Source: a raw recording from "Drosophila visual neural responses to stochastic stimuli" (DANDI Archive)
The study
The authors change ion channel expression in single cell types of the fly's motion-detection circuit and ask how the timing of excitatory and inhibitory inputs affects motion detection. Mi1 neurons are excitatory medulla inputs to T4, the direction-selective cells for moving light edges.

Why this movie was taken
It is one of many recordings collected to measure the responses of circuit neurons in control and manipulated flies. This is a living female control fly, no manipulation listed (Mi1_GC6f). Mi1 neurons in the optic lobe carry the calcium indicator GCaMP6f (brighter when calcium rises), imaged by two-photon microscopy at 930 nm. One grey fluorescence panel. The session used visual stimuli, but what was shown during this clip, and when, is not stored. The clip is an excerpt (raw frames 6155-6934 of 11576), 4 raw frames averaged per frame: 195 frames over 0-59.69 s, about 0.31 s apart, assuming 13 Hz (the series header says 3 Hz, taken to be an error). Averaging hides faster changes. Frames appear already motion-corrected, which can leave black margins and jumps; 1 px smoothing, fixed contrast, enlarged 2x. Horizontal stripes or uniform flicker are probably stray stimulus light. Scale not recorded; the picture may be rotated or mirrored. The clip was not chosen for its content and may be uneventful.

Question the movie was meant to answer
Does the calcium signal of Mi1 neurons in a control fly change over time during a visual-stimulus session, and if so where and how quickly?

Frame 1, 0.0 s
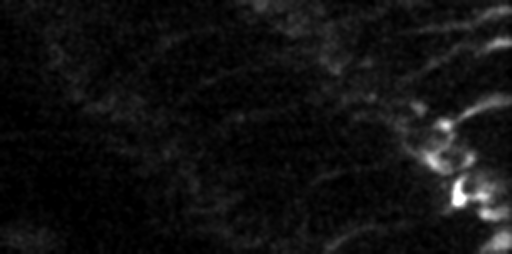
Mi1 neurons carry brightness information through the fly's medulla, one cell per column, so together they form a retinotopic map. From other work, each has a cell body in the outer cortex and a neurite running down its column, with arbors mainly in layers M1, M5 and M9-10 (PMC5991427). L1 supplies major input, and its glutamate is inhibitory, so when light rises and L1 hyperpolarizes, Mi1 is released from inhibition and depolarizes; GABAergic inhibition also shapes this ON response, so L1 is not the whole explanation (PMC6845231). Calcium then enters, and Mi1 releases acetylcholine onto T4 dendrites in M10, where its timing relative to other inputs helps create direction selectivity. The recording asks when and where that calcium changes in unmanipulated cells.

At this moment, Mi1 processes on one flank carry by far the strongest GCaMP6f signal, in compact swellings and loops joined to thin neurites; part of the brightest swelling is already at the display limit. The loops could be arbors curving around column cores or cytoplasm around dark nuclei; this frame cannot decide. Elsewhere, fine neurites run between faint, hazy bands that are probably arbor layers, though which layers is uncertain. Brightness here mixes calcium with indicator amount and focal depth, so the bright cluster is not yet evidence of activity. This frame serves only as a starting reference, and may not be a resting state.

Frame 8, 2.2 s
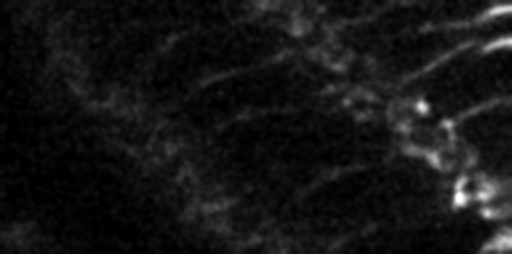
Mi1 columns are changing in opposite directions over about two seconds, so this is not a uniform rise or fall. From about 1.2 s, neurites and arbors away from the bright flank gain GCaMP6f signal, and both hazy bands become easier to see, the farther one by more than half. Meanwhile the neurite entering the upper part of the bright cluster and its terminal knob lose about a third of their signal, while the knob of the neighbouring column doubles by 2.2 s and the neurite leading to it brightens with it. The brightest loop dims only modestly, but its brightest part starts at the display limit, so its true fall could be larger.

Because Mi1 cells are retinotopic, neighbours can see different light: probably some are released from inhibition and gain calcium while others lose it. A knob and its neurite rising together, and gains in both bands at once, fit calcium changing along whole cells. A small focal shift could also trade signal between adjacent processes, so activity is likely but unproven.

The bright loops continue the row of the nearer band, where fainter rings now appear, favouring arbors over cell bodies around nuclei.

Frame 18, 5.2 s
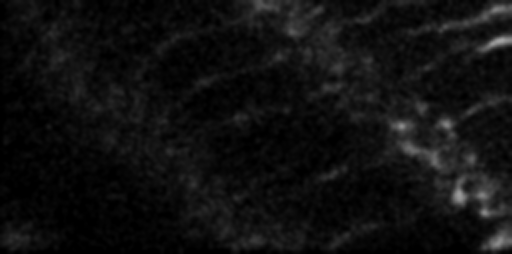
Mi1 neurons over most of the map lose GCaMP6f signal, most steeply between 4.3 and 5.2 s. The farther band, which had risen to about twice its starting signal by 4.3 s, loses more than a third of it, while the neurites between the bands and the upper arbors of the nearer band lose about half. The brightest loop, partly at the display limit when the clip began, falls mainly from 3.4 s and reaches about half by 5.2 s while keeping its ring shape. The isolated knob beside the upper cluster peaks near 2.5 s and nearly disappears together with its own neurite. Adjacent swellings last longer.

A fall in place, with outlines preserved and with bands, neurites and knobs dropping together, fits calcium being cleared along whole cells as Mi1 input drive declines, perhaps because inhibition returns. In other work GCaMP6f usually decays within a fraction of a second, so it could follow the shared fall over about one second, while the loop's slower decline would reflect slowly falling calcium. A brief move of the tissue out of focus could dim many cells too, and no stimulus timing links the decline to light.

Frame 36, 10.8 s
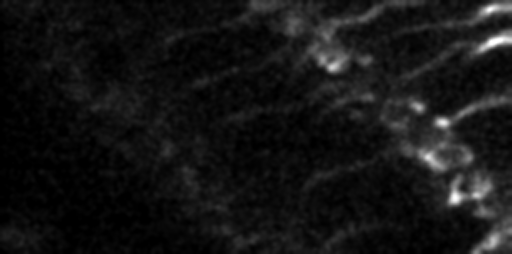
Mi1 arbors in the nearer band regain GCaMP6f signal after staying low until about 8 s. By 8.9 s several neurites and both bands are brighter, with most outlines unchanged, as expected if calcium rises along whole cells, probably through release from inhibition. The two bands then part: the farther one fades from 9.5 s while loops, knobs and the neurites entering the nearer band keep brightening, strongest at 10.8 s.

The clearest gain belongs to a column farther along the nearer band. Its compact arbor more than doubles between 8.9 and 10.8 s, and the neurite leading to it strengthens in step. The lower ring beside the knobs becomes easier to trace as it brightens, but its layout stays the same, so rising calcium in arbors already in the plane explains it more simply than new processes moving into focus. Because some columns gain while the farther band falls, the cells do not share a single input here; different columns probably receive different light.

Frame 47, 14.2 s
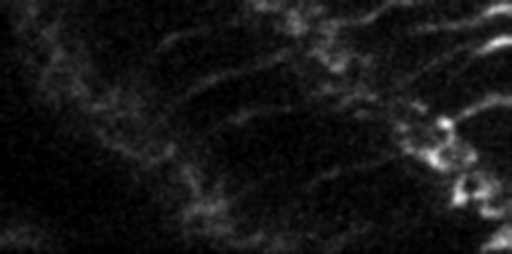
Mi1 neurons dim together, then much of the map switches on almost at once. Both bands and the neurites between them fall from 11.4 to 12.0 s; the nearer knob and ring recover by 12.9 s, but the farther band stays low to 13.5 s. At 13.8 s the farther band jumps by about two thirds between consecutive frames and by 14.2 s carries nearly twice its 13.5 s signal, while the neurites between the bands brighten with it. A rise this abrupt, shared by band and neurites with little change in layout, fits calcium entering many cells together, perhaps after a common change in light; GCaMP6f is fast enough to follow it.

By 14.2 s the farther band and several connecting neurites exceed their 10.8 s signal. The column farther along the nearer band that had been strongest since 11 s is falling, and the upper knob has faded but is still visible, whereas the lower knob and its ring stay strong. This reverses the earlier split between bands, so different groups of columns are active in turn. Tissue moving through focus cannot be excluded without a calcium-insensitive marker, but a gradual tilt would not easily give a step within a third of a second.

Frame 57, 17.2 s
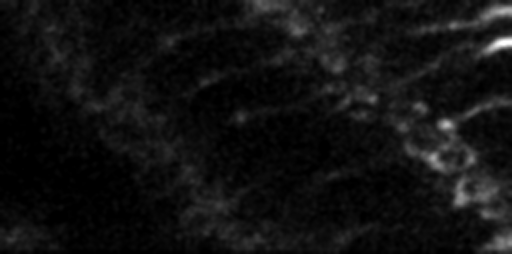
Mi1 neurons hold the shared gain for about two seconds, then lose part of it across both bands. The farther band keeps its signal to about 15.7 s, fades to 16.6 s and then stays level, still about a third above where it stood before the abrupt rise. In the nearer band the arbor loops dim with it, although the knob where a neurite enters is still strong at 15.7 s and then declines with its neurite and ring.

The bright ring keeps the same layout as it dims, apart from frame-to-frame unevenness, so the weaker signal more likely reflects lower calcium than a different plane. A rapid rise followed by a plateau and decline resembles known Mi1 behaviour: in other work, calcium in Mi1 jumps at light onset and relaxes to a plateau within about two seconds (PMC6845231). Nothing in this clip shows what the fly saw, so the resemblance is only suggestive. Small tissue movement contributes to the unevenness. The two brightest neurites outside the band stay strong, but parts of one are at the display limit.

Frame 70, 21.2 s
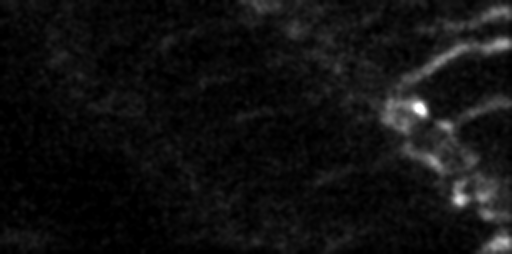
One Mi1 column at the upper end of the nearer band gains GCaMP6f signal while most other processes lose it. Its knob climbs from 17.8 s, most steeply between 19.7 and 20.9 s, to about two and a half times its earlier signal. The neurite running to that arbor becomes traceable from about 19 s, and the arbor ring beside the knob fills in over the same seconds. Meanwhile the farther band and the neurites between the bands hold level to 18.5 s, then fade until they are barely visible by 21.2 s.

Knob, ring and inner neurite rise on one time course and in fixed positions, which is what calcium spreading through a single small cell should produce, probably as inhibition eases in that column. The brighter stretch farther out dims at 21.2 s while the inner neurite strengthens, but a gap and slight offset separate them, so they are probably two different processes. With neighbouring columns changing little, a local gain against a falling background suggests different input to this column. A small tilt cannot be ruled out, but is not needed to explain these changes.

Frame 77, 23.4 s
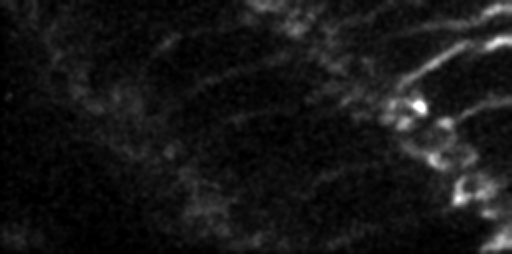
Mi1 neurons regain GCaMP6f signal across much of the map, reversing the preceding loss. The farther band creeps up from about 21.8 s, then jumps by more than half between 23.1 and 23.4 s, when several neurites between the bands and the hazy part of the nearer band also brighten. Most of the gain therefore comes within about 0.3 s, as fast as this recording can resolve, and fits calcium rising along many cells together. It comes about ten seconds after the similar abrupt rise at 13.8 s, so a repeated light stimulus is possible, though two events cannot establish a rhythm.

The bright knob shows little change but part of it is at the display limit; its ring and neurite are also still strong, so this column was active before the shared rise. The ring breaks into spots by 23.4 s, too fast for arbor remodelling, so slight movement or noise still alters fine detail.

The neurite approaching this arbor and the brighter stretch outside it keep their gap and offset, and are probably two processes.

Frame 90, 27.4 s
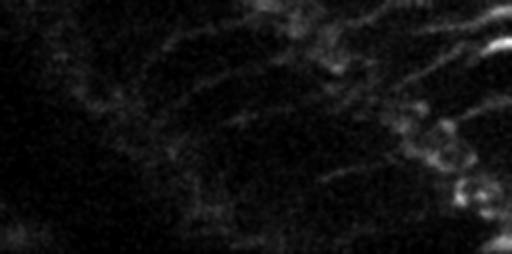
One Mi1 arbor at the upper end of the nearer band loses the GCaMP6f signal it had built up since about 18 s. Its knob falls quickly from 23.7 to 24.6 s, just as the shared signal rises elsewhere, declines little until 26.8 s, then drops again by 27.4 s to about a third of its peak. The neurite leading to it fades over the same interval, which fits calcium falling in one cell, probably as inhibition returns there. The neighbouring column's knob and neurite fluctuate and lose less.

The farther band keeps gaining to about 24.3 s and holds that level to 25.5 s, more than twice its level before the rise, then falls by half by 27.4 s. The neurites between the bands and the hazy part of the nearer band follow nearly the same course, so many cells share one input while the upper column keeps its own. This rise, hold and fall repeats the shape of the episode that began at 13.8 s. The outer bright stretch stays strong while the inner neurite fades, another sign that they belong to different processes. Fine detail inside the lower ring still varies from frame to frame.

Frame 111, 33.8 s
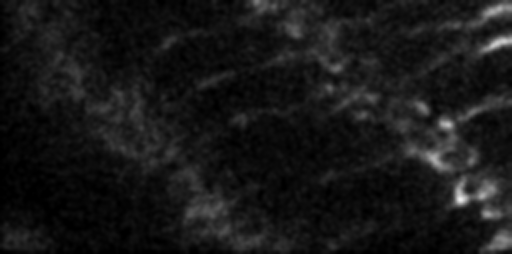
Mi1 columns brighten and dim on separate schedules here, then much of the map switches on within about a second. The column beside the one that had just faded gains GCaMP6f signal by 28.3 s in its neurite, knob and adjoining ring together, and is strongest at 31.4-32.6 s. An arbor farther up the nearer band strengthens from about 27.7 s with its neurite, peaks near 29.8 s and fades by 32.6 s. Joint gains in neurite and arbor with steady outlines fit calcium rising in individual columns, probably as inhibition eases locally.

After a brief shared rise at 28.0 s, the farther band and the neurites between the bands dim to a low at 32.9 s. The farther band then rises to nearly three times that level by 33.8 s, and the neurites brighten with it, while the active column starts to lose signal and the previously faded knob reappears. This is the third such abrupt shared rise, about ten seconds after the second, so a regularly repeated input is now a serious possibility. During the preceding low, the lower column was active rather than the upper one that had been active around 21 s; a tilt returning to one plane would be expected to reveal the same column each time.

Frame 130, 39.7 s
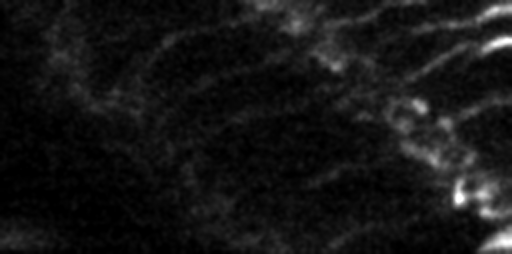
Mi1 neurons hold the shared gain for about five seconds, then the farther band fades while arbors in the nearer band gain GCaMP6f signal. From 33.8 to 38.5 s the farther band stays high and the neurites between the bands are easy to follow. It dips by about a fifth around 36.6-37.5 s and recovers fully by 38.2 s, a brief swing that could be calcium or brief defocus. From about 38.5 s the farther band and connecting neurites fall steadily, losing nearly half by 39.7 s.

The brightest arbor changes little until 38.5 s and then rises by about a quarter. The upper knob rises by more than half over the interval, with its inner neurite, and its ring becomes clear from about 38.8 s as it gains signal in step with the knob. Knob, neurite and ring rising together fit calcium entering one column as inhibition eases. The same knob rose around 21 s, also as the farther band faded, so the columns may be responding to a repeated sequence of light; the brightest arbor did not take part then, so the two episodes are not identical.

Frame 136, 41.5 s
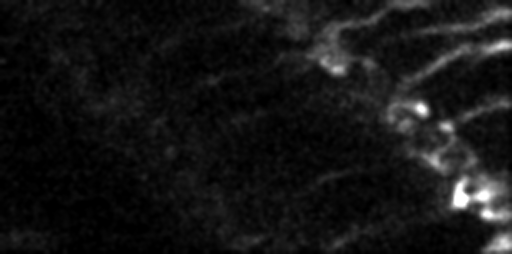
Mi1 arbors in the nearer band keep gaining GCaMP6f signal while the farther band and most neurites between the bands fade almost to background, continuing the divergence seen before 39.7 s. The brightest arbor rises to 41.5 s with its shape unchanged, and the ringed knob brightens with the neurite leading to it. An arbor farther up the band strengthens too, so that a neurite can be followed into it from about 40.9 s. Gains along at least three columns with stable outlines fit calcium entering as inhibition eases. More than half of the brightest swelling is now at the display limit, so its true rise is larger than it looks.

The outer neurite stretch dims as the inner one strengthens. Around 21 s they behaved the same way, with the outer stretch falling alongside the other outer neurite and the farther band while the inner one followed its knob, so they are better read as processes of different columns than as one neurite tilting through focus. Some movement may remain, but columns rising by different amounts while the farther band falls points mainly to separate inputs.

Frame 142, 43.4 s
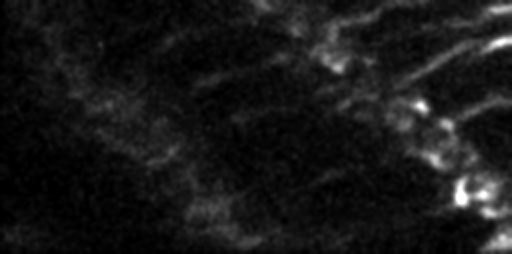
Mi1 neurons across the farther band regain GCaMP6f signal in an abrupt shared step. The band stays close to its low until 42.8 s, then nearly doubles by 43.4 s, when several neurites between the bands also reappear. A gain in band and neurites within about 0.6 s fits calcium rising in many cells together. It comes about ten seconds after the similar step near 33.5 s, and makes the fourth at that spacing, so a regularly repeated stimulus is the most likely cause, although the clip carries no record of one.

The nearer arbors peak between 41.8 and 42.5 s. The brightest one and the knob beside the ring have lost only about a tenth by 43.4 s, and much of that arbor is still at the display limit, so this is the start of a decline rather than a reversal. Cells in these columns could be receiving a different light change from those feeding the farther band, as in the earlier episodes. The ring beside the knob blurs slightly, so small movement may add to the changes.

A faint process leaves the brightest arbor toward the farther band, clearest at 43.1 s, and is probably that column's neurite continuing inward or outward. The outer and inner neurite stretches are offset again, which favours two processes.

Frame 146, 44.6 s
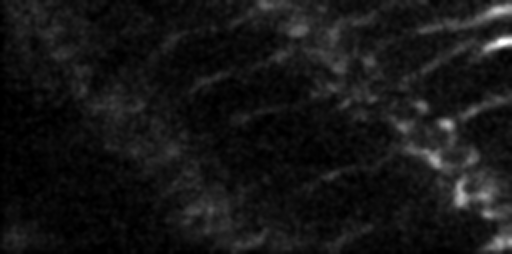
Mi1 arbors in the nearer band lose much of their GCaMP6f signal, probably as calcium falls in several columns, just after the shared rise in the farther band. The brightest arbor eases to 44.0 s, then loses a third between 44.0 and 44.6 s while keeping its looped outline. The knob of a column farther along fades faster, losing nearly half from 43.7 to 44.3 s, together with the neurite leading to it. Drops of this size within about half a second are compatible with GCaMP6f decay, so returning inhibition could explain them. The column between them dips at 44.3 s but keeps its knob and neurite, so the loss is not uniform.

The farther band peaks near 44.0 s and slips a little, but at 44.6 s is still nearly twice its level before the step, and the neurites between the bands remain easier to follow than at 42.8 s. The columns that had been active while the farther band was low are thus falling as the shared signal holds. The column at the upper end behaved similarly around 24 s. Because the loops and rings keep their layout, lower calcium in those cells is a better explanation than tilt, although small movements may contribute.

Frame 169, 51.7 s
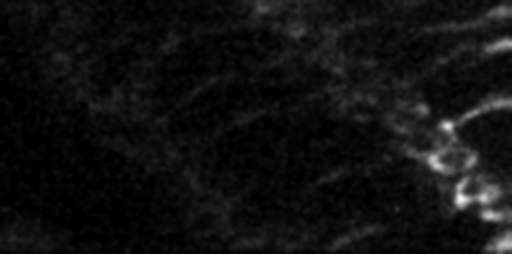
Two neighbouring Mi1 columns probably take up calcium together late in this interval. The farther band and connecting neurites first hold most of their raised signal to about 46.8 s, then fade to a low by 49.2 s, when the nearer-band arbors are dim too. Between 49.2 and 50.5 s one column's neurite and knob double and its ring brightens by three quarters, while the brightest arbor gains more than half; most of that gain remains at 51.7 s. The ringed knob of the next column, the upper part of the same band and the neurites between the bands gain little, so the rise is local. A shared release from inhibition in columns viewing neighbouring points would fit, with GCaMP6f fast enough to follow.

The arbor layout is largely kept from 48.0 to 51.7 s, which supports activity. Outlines look blurred at 49.2 s and sharper at 50.5 s, so refocusing may enlarge the jump, but weak signal alone also blurs them. Once again individual columns are active while the farther band is low: this time mainly the lower one, as around 30 s, whereas the upper one dominated around 21 s and shared the lead with the brightest arbor near 42 s. That change of column suggests varying local input rather than tissue tilting back to the same plane.

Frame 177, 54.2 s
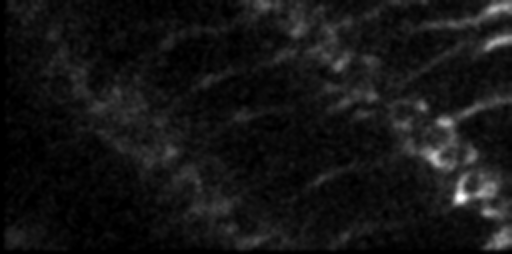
Mi1 neurons regain GCaMP6f signal across much of the map after a brief local response. The knob at the upper end and its neurite first brighten to a peak near 52.9 s while the farther band stays faint, then fade again by 54.2 s. The farther band starts to rise at about 53.2 s and by 54.2 s is nearly twice its low, together with the upper part of the nearer band and the neurites between the bands. Gain shared by both bands and neurites fits calcium rising along many cells, probably as inhibition eases. It begins about ten seconds after the step near 43.3 s, though this rise is more gradual than the earlier ones.

The lower knobbed column differs: its neurite and knob hold to about 53.2 s, then weaken together. The brightest arbor dips at 53.8 s but recovers at 54.2 s as the farther band rises, so this is not purely an exchange between bands. This is the fifth shared rise at roughly the same spacing, which favours a repeated stimulus over irregular movement. The ring beside the knob shows a smaller inner loop at 54.2 s and the frame shifts slightly, so small movement may still add to the change.

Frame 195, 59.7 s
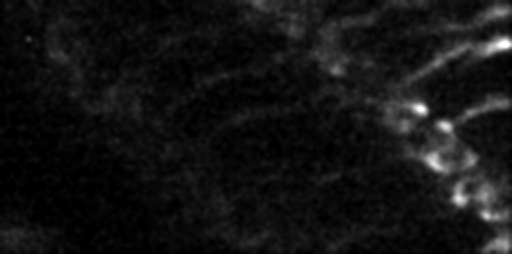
Mi1 neurons complete another shared rise and fall, after which single columns become active again. The farther band climbs until 56.9 s, drops by about a third by 57.5 s and is nearly back to its low at 59.7 s, with the neurites between the bands. In the nearer band the lower knob, its neurite and ring are weakest around 55.1-56.0 s; the brightest arbor follows its own course, dipping at 55.7 s and rising by 56.3 s. The upper knob recovers from about 55.4 s and the lower one from about 56.6 s, and both are strong at 59.7 s. Each rises with its neurite and ring, which fits calcium rising in those columns, probably as inhibition eases.

The upper knob also rose near 21 and 42 s as the farther band lay low, but the lower one changed little at those times. Shared rises near 14, 23, 33, 43 and 54 s give a cycle of about ten seconds, more regular than expected from body movement, and different columns lead in successive lows. A repeated visual stimulus with varying local content is the best reading; without stimulus timing it remains an inference, and small focal shifts cannot be excluded. Mi1 signal therefore changes over about a third of a second to several seconds, both across the map and in individual columns.

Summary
Mi1 neurons carry brightness signals through the medulla, one cell per column. From other work, light hyperpolarizes L1, which eases glutamatergic inhibition of Mi1, with GABAergic inhibition also shaping the response (PMC6845231); calcium enters and Mi1 excites T4. Here GCaMP6f signal changed in two ways. First, the farther band, most neurites between the bands and the hazy part of the nearer band rose together, roughly doubling, at about 13.8, 23.4, 33.5, 43.3 and 54 s. The first four rises took under a second; the gain was held for two to five seconds and then faded. Before 13 s the swings were smaller and less regular. Second, single columns of the nearer band rose with knob, neurite and ring together, often while the farther band was low: an upper arbor and the lower knob near 11 s, the upper knob near 22 s, the lower knob near 31 s, the brightest arbor and upper knob near 42 s, and the lower knob near 51 s. Arbor layout was largely kept throughout, so small movements probably added noise rather than causing these changes.

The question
Yes: the signal clearly changes, and in both space and time. The shared rises happen within about 0.3 to 0.9 s and recur about every ten seconds (assuming the 13 Hz frame rate). The local rises take one to several seconds; the brightest arbor and upper knob then fell steeply at 43.7-44.6 s. The strongest evidence for calcium is that knob, neurite and ring of one column change together in fixed positions, that the shared rise spans band and neurites with little displacement, and that different columns lead in successive lows. A cycle near ten seconds also appears in the same fly's second recording and in another control fly, and weakly in a third. Stimulus drive is therefore likely. Without stimulus timing or a calcium-insensitive marker no single change can be called a light response, display saturation hides the largest peaks, and averaging hides faster ones.

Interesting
1. The ten-second cycle, with fast rise, plateau and fade, resembles Mi1 responses to five-second full-field flashes in other work, which jump and settle to a plateau (PMC6845231). A regular stimulus shared across flies fits better than body movement. Confidence is moderate to high for the cycle, moderate for a stimulus cause. Stimulus timestamps would test it.

2. Single columns rise on separate schedules: the upper knob peaked near 22 and 42 s and was rising at 59.7 s, while the lower knob was strongest near 31 s. Each Mi1 may follow its own point in visual space. The upper knob's roughly 20 s spacing rests on few events, so confidence in that period is low; confidence is moderate that the columns carry different calcium signals. Mapping receptive fields with small spots during volumetric imaging would test it.

3. Nearer-band arbors form rings with knobs where neurites enter, whereas the farther band is hazy. Mi1 may arborize around column cores in one layer and more diffusely in another, though focal depth or labelling could contribute. Confidence is moderate for the rings, low for the layers. Sparse labelling with a neuropil marker, compared with electron microscopy reconstructions, would test it.

